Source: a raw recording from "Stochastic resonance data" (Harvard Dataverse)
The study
The authors patch-clamp isolated rabbit sinoatrial node (heart pacemaker) cells, inject sine-wave or noise currents of different amplitudes, and image calcium, to examine the role of stochastic resonance (an effect in which added noise can change the response to a weak signal).

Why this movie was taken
It is one of forty calcium recordings with noise, not chosen for what it shows; some may be repeat trials on one cell. Perforated-patch current clamp; no drug is listed. Left: calcium indicator fluorescence (dye not recorded), grey, fixed contrast. Right: the same field as smoothed dF/F, black 0 to white 1.16, relative to each pixel's slowly varying 25th percentile; movement or focus shifts also show here. 500 frames, 40 ms each, cover the whole 0-20 s; each averages 4 camera frames (100 per second, inferred), binned 2x2. No noise for 0-10 s (frames 1-250), the recording's own baseline; 25 pA white-noise current through the pipette for 10-20 s (frames 251-500; timing from the protocol, consistent with the voltage trace). Voltage is not shown, pixel size is unknown, and the stack may have been filtered in time. Other cells or debris may be in view; no label identifies the patched cell. A straight horizontal step or fine grid is probably a camera artefact.

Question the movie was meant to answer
Does calcium activity in the cell differ between the baseline and the noise period, and if so, how?

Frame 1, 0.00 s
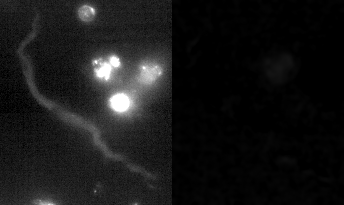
The long, thin, winding cell is most likely the sinoatrial node pacemaker cell, since its slender, tapering form suits this cell type, although no label confirms that it is the patched one. In rabbit node cells generally, two coupled processes drive each beat. Ryanodine receptors on the sarcoplasmic reticulum release small local calcium puffs late in diastole, and the sodium-calcium exchanger turns these into inward current. Together with the funny current and calcium channels, this brings the membrane to threshold. The action potential then opens L-type channels and triggers a cell-wide calcium transient, after which SERCA refills the store. The experiment keeps this machinery intact under perforated patch and, after 10 s, adds 25 pA white noise, testing whether random current changes how often the cell releases calcium, or how well it does so.

At this moment the cell is at low calcium: its dye signal is dim and even along its length, and dF/F is near zero, with no transient or clear local release. One frame cannot separate a diastolic pause from dormancy. The very bright, rounded bodies are probably damaged, calcium-loaded or dye-trapping cells; the faint dF/F over one cluster may be only slow drift or movement there.

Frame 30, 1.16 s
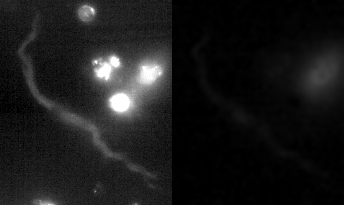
The thin cell fires a spontaneous beat, before any noise is applied, so its low calcium at the start was a pause between beats rather than dormancy. From about 0.2 s, small spots light first on the lower arm and upper middle, then along the whole cell, and its indicator signal creeps up by roughly a tenth by 0.40 s. This is a late-diastolic ramp, probably ryanodine-receptor releases and slow depolarisation reinforcing each other. At about 0.45-0.48 s calcium jumps from tip to tip, with no travelling front resolved within a frame, as expected if an action potential opened L-type channels and triggered ryanodine receptors along the whole membrane.

The cell also contracts: its bends pull straighter, then return by 0.96 s as calcium falls, so myofilaments respond to the transient. This movement adds to dF/F at the edges. Decay takes a few hundred milliseconds, probably through SERCA and sodium-calcium exchange, leaving a slight residue at 1.16 s.

One bright rounded body brightens at 0.20 and 1.16 s but not with the beat, suggesting its own calcium oscillation, independent of this cell.

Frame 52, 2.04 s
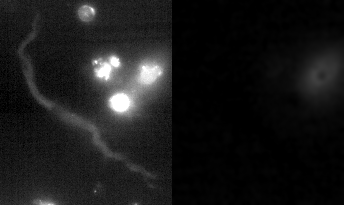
The thin cell finishes clearing calcium from its beat and then stays in a long pause. The residue left at 1.16 s is almost gone by 1.44 s, probably as SERCA refills the store and sodium-calcium exchange extrudes the rest. No second transient or contraction is seen by 2.04 s, about 1.5 s after the beat. Isolated rabbit node cells commonly beat two or three times per second, so this cell is slow or irregular before any noise. A compact spot on its thick middle part at 1.60-1.64 s is probably a local ryanodine-receptor release, since it stands out from background in consecutive frames, but it does not spread and triggers no beat.

The rounded body falls quiet at 1.76-1.88 s and brightens again by 2.04 s, roughly 1.0 s after its last rise, while the thin cell rests. This strengthens the case for an independent oscillator. Its ring fills in between 1.16 and 1.32 s, perhaps because calcium rises first at the periphery, though detector saturation could also darken the centre.

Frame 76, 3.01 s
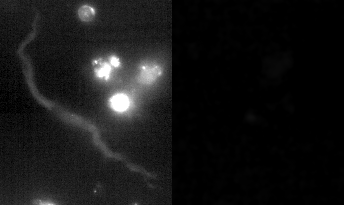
The thin cell remains in its long diastolic pause, with neither a cell-wide transient nor a contraction, now about 2.5 s after its beat. Its pacemaker mechanism is probably failing to reach threshold often, even without noise. Local signals still appear on the cell: a compact spot on its thick middle part near 2.3 s, one on the lower arm just below the bend at 2.85 s, then another on the middle at 3.01 s. The two middle spots lie at almost the same place, where one also lit at 1.60 s, so this is probably a recurring ryanodine-receptor release site rather than camera noise. The releases are too sparse or weak so far to drive enough sodium-calcium exchange current for an action potential.

The rounded body peaks near 2.20 s and returns to baseline by 2.69 s, continuing a roughly 1 s rhythm without the thin cell. Its dark centre at 2.04 s fills as the body becomes brightest, which argues against detector saturation and favours calcium rising first at the periphery, then spreading inward.

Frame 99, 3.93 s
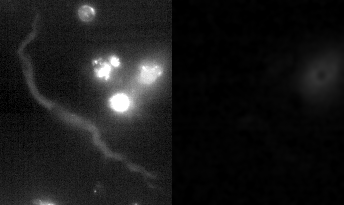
The thin cell is still in its diastolic pause, now about 3.4 s after its beat, but its calcium store appears to be leaking in local releases. Separate dF/F patches appear at the bend and the lower end of the upper arm at 3.45 s, then as a loose string along the thick middle, bend and lower arm at 3.61-3.65 s. By 3.77 s mainly the bend remains, and by 3.93 s the cell is almost quiet. The string includes the middle site active at 2.3 and 3.01 s and the lower-arm site active at 2.85 s, while the bend is a third site that lights several times here. Recurring ryanodine-receptor clusters are therefore more likely than camera noise. The patches neither merge into a transient nor cause contraction, so any inward exchanger current they drive is probably subthreshold.

The rounded body completes another cycle, rising by 3.17 s, fading by 3.77 s and rising again at 3.93 s. Its centre again lags at onset but stays brightest during decay, consistent with slow inward calcium spread, perhaps into a nucleus.

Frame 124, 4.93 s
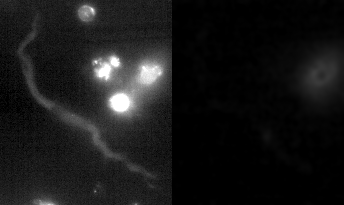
The thin cell still does not beat, now about 4.4 s into its pause, but its local calcium activity seems to quieten and then return. It is almost silent at 4.09 s and shows one weak spot near its lower bend at 4.25 s. Faint patches reappear along the middle from 4.61 s, and by 4.93 s they sit mainly at the bend and trail into the lower arm. The bend's repeated activity suggests a favoured cluster of ryanodine receptors, perhaps one that recovers quickly once its store refills. The shift in position could be calcium recruiting neighbouring sites or independent openings; signals this faint cannot separate the two. Without a whole-cell transient or contraction, these releases probably remain subthreshold, although similar patches preceded the first beat.

The rounded body peaks near 4.09 s, is back at baseline by about 4.61 s and starts again from its periphery at 4.93 s. Its steady 1 s rhythm continues without affecting the thin cell.

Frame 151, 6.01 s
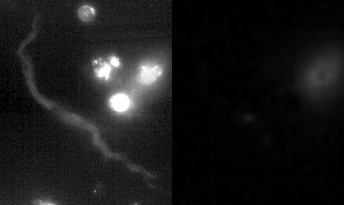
The thin cell stays in diastole, now about 5.5 s after its beat, while its local calcium release shifts from the lower bend to the thick middle part. A compact spot there fires near 5.3 s, again near 5.7 s and again at 6.01 s, each time at nearly the same place and lasting only a few frames. The intervals of about 0.3-0.4 s suggest a favoured ryanodine-receptor cluster that recovers quickly, perhaps once SERCA has refilled its local store. Between 5.65 and 5.85 s the release is broader: the upper arm brightens slightly along its length and a weak string crosses the middle. Because this neither grows into a cell-wide transient nor triggers contraction, recruitment between sites is probably too weak, or the exchanger current too small, to reach threshold.

The rounded body peaks near 5.13 s, is quiet by 5.65 s and rises again from its periphery at 6.01 s, keeping its roughly 1 s rhythm.

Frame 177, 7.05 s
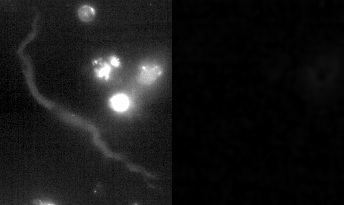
The thin cell remains in diastole, now about 6.5 s after its beat, with only brief, scattered calcium releases and no transient or contraction. The compact release on its thick middle part is gone by 6.17 s, so that ryanodine-receptor cluster probably closes quickly while calcium diffuses away and is pumped back by SERCA. After a quiet spell, a spot appears at 6.53 s near the upper end of the thick part, followed at 6.69 s by a weaker one at the familiar lower bend. No signal is seen travelling between these separated sites, which favours independent openings over a propagating wave. A further, broader patch lights the thick middle at about 6.93-6.97 s and is gone by 7.05 s. Local release thus continues but is not building steadily toward a beat; it probably remains too unsynchronised to bring the membrane to threshold.

The rounded body peaks near 6.17 s, is back at baseline by 6.89 s and begins another peripheral rise at 7.05 s, again without a response in the thin cell.

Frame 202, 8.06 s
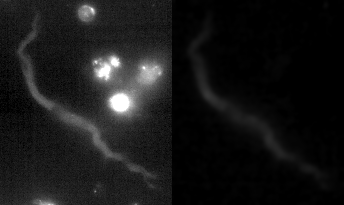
The thin cell breaks its long pause and starts a second spontaneous beat, about 7.6 s after the first and still before any noise. By 8.06 s, calcium has risen together from the upper tip to the lower end. A wave creeping from one release site would leave part of the cell dark, so this favours an action potential opening L-type channels and triggering ryanodine receptors throughout. The rise is still modest and the bends have not visibly straightened, so this is probably the early upstroke, with contraction lagging calcium.

Local release continues in the pause: a spot lights the upper end of the thick part near 7.3 s and another the middle at about 7.7 s, and neither triggers a beat. From about 7.8 s the upper arm brightens slowly, a spot returns on the middle at 7.90 s, and by 8.02 s the whole cell is faintly raised. This late ramp may have helped the membrane reach threshold through sodium-calcium exchange, or partly reflect its depolarisation.

The rounded body peaks near 7.3 s, is quiet by 7.90 s and is still quiet at this upstroke.

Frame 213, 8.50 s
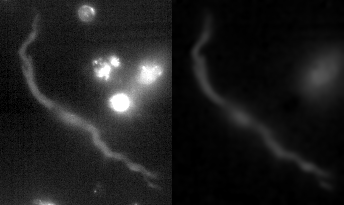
The thin cell completes its second spontaneous beat, confirming the event at 8.06 s as an early upstroke. Calcium climbs steeply along the whole cell by 8.14 s, peaks around 8.22-8.26 s and is mostly cleared by 8.50 s. This fast rise and slower fall fit synchronised ryanodine-receptor release, then SERCA reuptake and sodium-calcium exchange. The bends are straightest near the peak and return by 8.42-8.50 s, so the myofilaments relax as calcium falls; the dark edge along the upper bend is this movement.

During late decay, calcium lingers most in the thick middle, although the peak was brighter on either side. This segment probably holds the nucleus, where calcium tends to clear slowly.

The rounded body starts rising from its periphery around 8.26 s, just after the upstroke. The timing is roughly that of its own rhythm, about 1.2 s after its previous onset, so chance overlap remains likelier than coupling.

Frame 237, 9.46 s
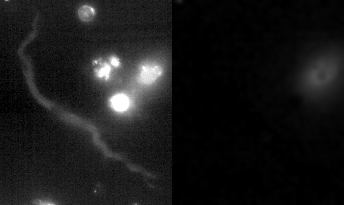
The thin cell clears its second transient and returns to diastole, closely repeating its recovery from the first beat. Calcium is low along both arms by 8.66 s, lingers faintly in the thick middle at 8.82 s and is near baseline by 8.98 s, which fits SERCA and sodium-calcium exchange working normally and a slower-clearing, probably nuclear, region. After a silent moment at 9.14 s, a compact spot lights on the thick middle at 9.30 s and is gone by 9.46 s. This is probably a ryanodine-receptor release about 1.2 s after the upstroke, so the store has likely refilled enough to release locally, yet no beat follows. With about half a second of baseline left, the cell has beaten only twice, so impulse initiation seems to be its weak step.

The rounded body is quiet by 8.98 s and rises again from its periphery by 9.46 s. Its cycle has lengthened slightly, from about 1 s to 1.2 s, but the beat did not visibly reset it.

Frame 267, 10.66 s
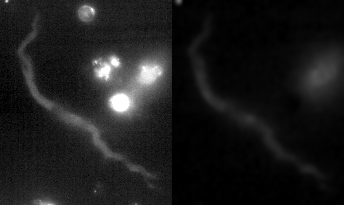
The thin cell starts a third beat about 0.6 s after the noise current begins, the first sign of what it does with that input. It is almost silent at 10.46 s, yet by 10.66 s calcium has risen modestly from tip to tip with the bends not yet straightened, so this is probably an early upstroke. The simultaneous rise again favours an action potential opening L-type channels over a creeping wave. At 10.62 s, as the whole cell faintly brightens, the usual release site on the thick middle already stands out, so that cluster may have been recruited first or have contributed current.

This beat follows the last by about 2.6 s, against 7.6 s before. Random inward current could have carried a membrane resting near threshold across it, but one beat in an irregular cell could be chance. Earlier local release was sparse: faint spots at 9.66 s on the middle and 10.06 s below the bend both faded, and the build-up from 10.58 s lasts only about 0.1 s.

The rounded body is quiet by 10.46 s and rises again by 10.66 s, on its own 1.2 s schedule; this second near-coincidence with a beat still does not show coupling.

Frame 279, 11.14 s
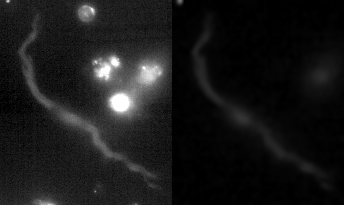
The thin cell carries its third beat through as a full cell-wide transient, confirming that the faint rise at 10.66 s was an upstroke. Calcium jumps along the whole length by 10.74 s, peaks around 10.82-10.90 s and is mostly cleared by 11.14 s. The bends are straightest at 10.82-10.90 s, slightly after the steep calcium rise, and then return, as expected if the myofilaments follow calcium.

Brightness, duration and contraction closely resemble the second beat, although the display is close to its ceiling at the peak. So once threshold is crossed, L-type entry, ryanodine-receptor release and removal by SERCA and exchanger probably run much as before noise. If noise is acting, it more likely affects when the cell fires than how strongly it releases calcium. The thick middle again peaks below its flanks and clears last, supporting a nuclear region there.

The rounded body peaks near 10.74 s and fades to a small central remnant by 11.14 s, on its usual course.

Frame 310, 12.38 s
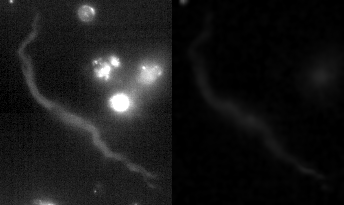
The thin cell clears its third transient, rests, and begins a fourth beat, its second in about 2.4 s of noise, against two in the whole 10 s baseline. Calcium is near baseline by 11.54 s and the main body stays almost silent until about 12.26 s. By 12.38 s it has risen modestly along both arms and the middle, with the bends not yet straightened, as in earlier upstrokes. The interval is about 1.7 s, after 2.6 s and 7.6 s, so the noise is probably helping the membrane reach threshold more often, though the baseline was irregular.

The usual release site on the thick middle lights first, faintly at 12.30 s and more strongly at 12.34 s, just before the whole cell follows. Release there may add exchanger current as noise depolarises the membrane, or be the first cluster to respond to that depolarisation; without voltage the order of cause is open. The faint streak along the lower arm from 11.54 s persists on a narrow line, so it may be incomplete mechanical return rather than calcium release.

The rounded body peaks near 11.98 s and is already fading as this beat starts, which weakens the case for coupling.

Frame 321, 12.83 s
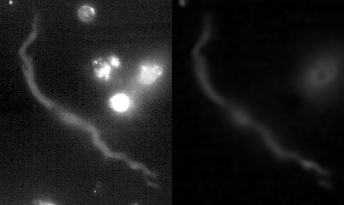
The thin cell completes its fourth beat as another full cell-wide transient, confirming the faint rise at 12.38 s as an upstroke. Calcium is already high from tip to tip by 12.46 s, peaks around 12.55-12.59 s and has mostly cleared by 12.83 s. After only about 1.7 s of recovery, the transient resembles the one that followed a 7.5 s pause, so SERCA has probably refilled the store well within the shorter interval, although the display is near its ceiling at the peak. That again points to noise acting, if it does, on firing timing rather than release strength.

Contraction lags calcium: the bends still hold their shape at 12.46 s, are straightest at 12.55-12.59 s and relax by 12.83 s. The thick middle again peaks below its flanks yet is among the last parts to clear, consistent with a nucleus there.

The rounded body stays quiet through the peak and rises from its periphery only at 12.83 s, further evidence that it does not trigger these beats.

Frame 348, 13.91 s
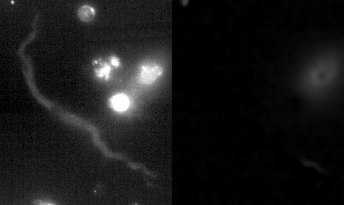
The thin cell clears its fourth transient and returns to diastole, with no fifth beat by 13.91 s, about 1.5 s after the last upstroke. Noise is therefore not pacing it at a fast, fixed rate. Calcium falls steeply by 12.99 s, lingers longest in the thick middle and is close to baseline by 13.39 s, so SERCA and sodium-calcium exchange probably clear it much as before noise.

At 13.55 s a compact spot appears on the upper part of the thick middle, and it is gone by 13.71 s. Because that region was dark just before, this is more likely a new ryanodine-receptor release than leftover calcium. It comes about 1.2 s after the upstroke, as after the second beat, so local release persists under noise but again fails to trigger a beat.

The streak on the lower arm fades only slowly, still favouring incomplete mechanical return. The rounded body peaks near 12.99 s, falls silent by 13.71 s and rises from its periphery at 13.91 s, while the thin cell rests.

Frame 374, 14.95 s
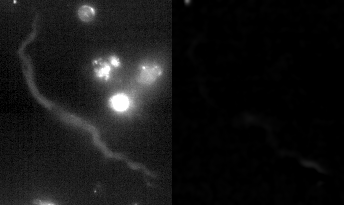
The thin cell stays in diastole, now about 2.5 s after its fourth upstroke, but its calcium twice rises weakly along most of its length without becoming a beat. At 14.07 s the upper arm, middle, bend and lower arm all brighten by a few per cent together, and the rise is gone within about 0.2 s. After a silent spell, a stronger rise spans the upper arm, middle and bend at 14.79-14.83 s. Earlier upstrokes reached a full transient within a frame or two, but by 14.95 s this one has weakened, leaving a spot on the middle and no contraction.

Baseline release was mostly patchy, with separate regions flickering on their own, whereas these rises are brief and shared by distant regions. Such synchrony suggests a brief noise-driven depolarisation admitting a little calcium or recruiting several ryanodine-receptor clusters at once; without voltage, neither is established. Noise thus does not guarantee firing: this pause already nearly equals the 2.6 s interval that spanned noise onset.

The rounded body peaks near 14.07 s, decays toward its centre and is quiet by 14.79 s, so it does not account for the second rise.

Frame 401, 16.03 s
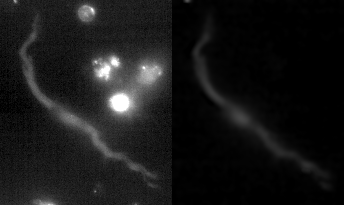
The thin cell fires a fifth beat, its third in about 6 s of noise against two in 10 s of baseline. The interval is roughly 3.2 s, longer than the last two, so noise, if it is driving this, makes firing more frequent without making it regular.

The approach is not silent. A bright spot lights the usual site on the thick middle at about 15.07 s, and between then and 15.4 s the whole cell brightens weakly in brief bouts that do not fire. As these fade, the middle site releases strongly at 15.43-15.47 s and has dimmed by 15.55 s; within the next two frames calcium jumps from tip to tip. The spot clearly precedes the upstroke, so it is not the action potential's first response. It may have added sodium-calcium exchange current as noise nudged the membrane to threshold, although similar spots have failed.

The bends are largely straight by 15.71 s, begin returning by 15.87 s and have mostly relaxed by 16.03 s. Calcium has fallen steeply by then, lingering in the thick middle, so release and clearance again resemble baseline beats.

The rounded body peaks around 15.15-15.31 s and is fading before the beat, still independent.

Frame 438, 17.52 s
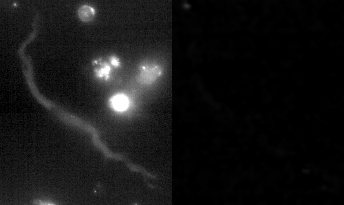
The thin cell clears its fifth transient and returns to diastole, with no sixth beat by 17.52 s, about 1.9 s after the last upstroke. Calcium is faint by 16.27 s, a trace by 16.51 s and near baseline by 16.75 s. SERCA and sodium-calcium exchange therefore probably work about as well as before noise, again with the thick middle clearing last. The small streaks left near the lower tip stay in place, which still favours incomplete mechanical return.

After a quiet moment at 17.03 s, weak patches appear on the thick middle and just below it at about 17.2-17.3 s. By 17.39-17.47 s the upper arm, middle and lower arm brighten slightly together, with a spot below the bend, and the rise has faded by 17.52 s without contraction. Like the rises at 14.07 and 14.79 s, this shared timing suggests a small depolarisation reaching the whole cell, with local ryanodine-receptor release on top. Ongoing noise thus still leaves long pauses in which such activity stays subthreshold.

The rounded body rises from its periphery by 16.27 s, becomes brightest centrally at 16.51 s and is silent by 17.27 s. It is still quiet at 17.52 s, so its cycle is lengthening slightly.

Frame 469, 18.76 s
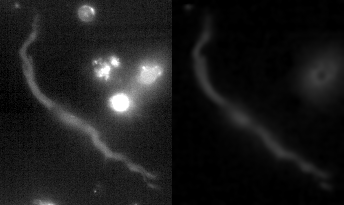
The thin cell fires a sixth beat, its fourth in under 9 s of noise against two in the 10 s baseline. The interval is roughly 2.7 s, so firing remains more frequent than before noise but still irregular. The cell is almost silent at 17.92 s, then calcium climbs gradually along its whole length from about 18.04 s to a plateau near a tenth above rest at 18.2-18.28 s, with spots on the thick middle and upper arm. Unlike the rise at 14.79 s, this one persists and is followed by a beat. It resembles the ramp before the first beat and may be several ryanodine-receptor clusters opening together or a slow depolarisation admitting calcium, either of which could help noise carry the membrane to threshold.

Calcium is high from tip to tip by 18.36 s with the bends still in place. They straighten by 18.56 s and relax by 18.76 s, when calcium has mostly cleared except in the probably nuclear middle. Release, contraction and removal thus again resemble baseline beats.

The rounded body is bright by 17.72 s and restarts from its periphery at 18.76 s. Its last cycles took about 1.2-1.3 s, slightly longer than the 1.0-1.1 s near 13-14 s, and the thin cell's beats do not reset it.

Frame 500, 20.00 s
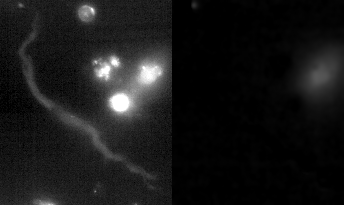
The thin cell clears its sixth transient and ends the recording in diastole, with no seventh beat by 20.00 s, about 1.7 s after the last upstroke. Calcium is faint by 18.96 s, lasts slightly longer in the probably nuclear middle, and is near baseline by 19.40 s. SERCA and sodium-calcium exchange thus probably remove it as they did before noise. A compact release lights the thick middle near 19.88 s without triggering a beat, so the store has refilled enough to release again.

Overall, the cell beat four times during noise against twice in baseline, with intervals of about 1.7-3.2 s instead of one of 7.6 s. Transient duration, decay and contraction changed little, and peak height drifted down by only about a tenth. Isolated releases occurred in both periods, but brief weak rises shared along the whole cell, at 14.07, 14.8, 15.1-15.4 and 17.4 s, were seen in the noise and had no clear baseline counterpart apart from the pre-beat ramps. The noise current therefore probably moves a membrane hovering below threshold, sometimes only partway and sometimes far enough to fire, still irregularly. Six beats in one trial cannot by themselves exclude chance or establish stochastic resonance, which needs several noise amplitudes.

The rounded body falls silent by 19.60 s and rises again by 19.80 s without any beat, supporting its independence.

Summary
The thin cell, probably the patched pacemaker cell, behaves like a working but poorly triggered oscillator. In node cells generally, local ryanodine-receptor release drives sodium-calcium exchange current. With membrane ion currents, this brings the membrane to threshold, and the action potential triggers cell-wide release.

Here the cell beats at about 0.5 s, then pauses for 7.6 s while local releases recur at separate sites, above all one spot on its thick middle (1.6-7.9 s). It beats again near 8.06 s. After noise starts at 10 s, it beats near 10.66, 12.38, 15.6 and 18.3 s, ending in diastole. In each beat, calcium rises from tip to tip without a resolved wave, the bends straighten slightly later, and calcium clears over a few hundred milliseconds, probably through SERCA and the exchanger. These steps look similar throughout, so reaching threshold, rather than releasing or removing calcium, seems to be the weak step. A nearby rounded body oscillates independently.

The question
Largely answered for this cell. Calcium transients are more frequent during noise: four in 10 s (10.66, 12.38, 15.6 and 18.36 s) against two in baseline (0.48 and 8.06 s). Intervals within the noise are about 1.7, 3.2 and 2.7 s, against 7.6 s in baseline; one of 2.6 s spans noise onset. Transient width stays near 0.3 s; peaks are about a tenth lower on average, a drift already under way in baseline. Between beats, isolated releases occur in both periods, but noise adds brief weak rises shared by distant parts of the cell (14.07, 14.8, 15.1-15.4 and 17.4 s).

Two beats against four could be chance alone. However, in four other slow or quiet recordings of this protocol (588, 592, 611 and 617), calcium rises tend to come at the same moments of the noise as here, for example near 10.6, 12.3, 14.0, 14.7 and 15.55 s. Pooled, this match is closer than at any other time shift, and it is absent in baseline. The same noise waveform was therefore probably replayed, and its larger depolarising swings probably set when this cell fires. A rapidly beating cell (618) shows no such locking. One amplitude in this cell cannot show stochastic resonance.

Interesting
1. One spot on the thick middle releases repeatedly (1.6, 2.3, 3.0, 5.3, 5.7, 6.0 and 9.3 s), usually without a beat, yet it lights just before or early in the upstrokes at 10.66, 12.38 and 15.6 s. It may be a large or sensitive ryanodine-receptor cluster. Recurrence is fairly sure; a triggering role has low confidence, since depolarisation could also recruit it. Align full-rate calcium with voltage, then test ryanodine or exchanger block.

2. The rounded body cycles every 0.9-1.3 s, with its periphery brightening before its centre (4.93, 9.46 and 13.91 s). It may be a calcium-overloaded cell with store-driven waves. Independence from the thin cell is fairly sure; identity and mechanism are guesses. Image it confocally with a membrane dye, then deplete its stores.

3. The thick middle peaks below its flanks and clears among the last (8.50 and 12.83 s), suggesting a nucleus that slows calcium exchange. Confidence is moderate, since thickness and movement also affect dF/F. Use a nuclear dye, confocal line scans and a contraction blocker.

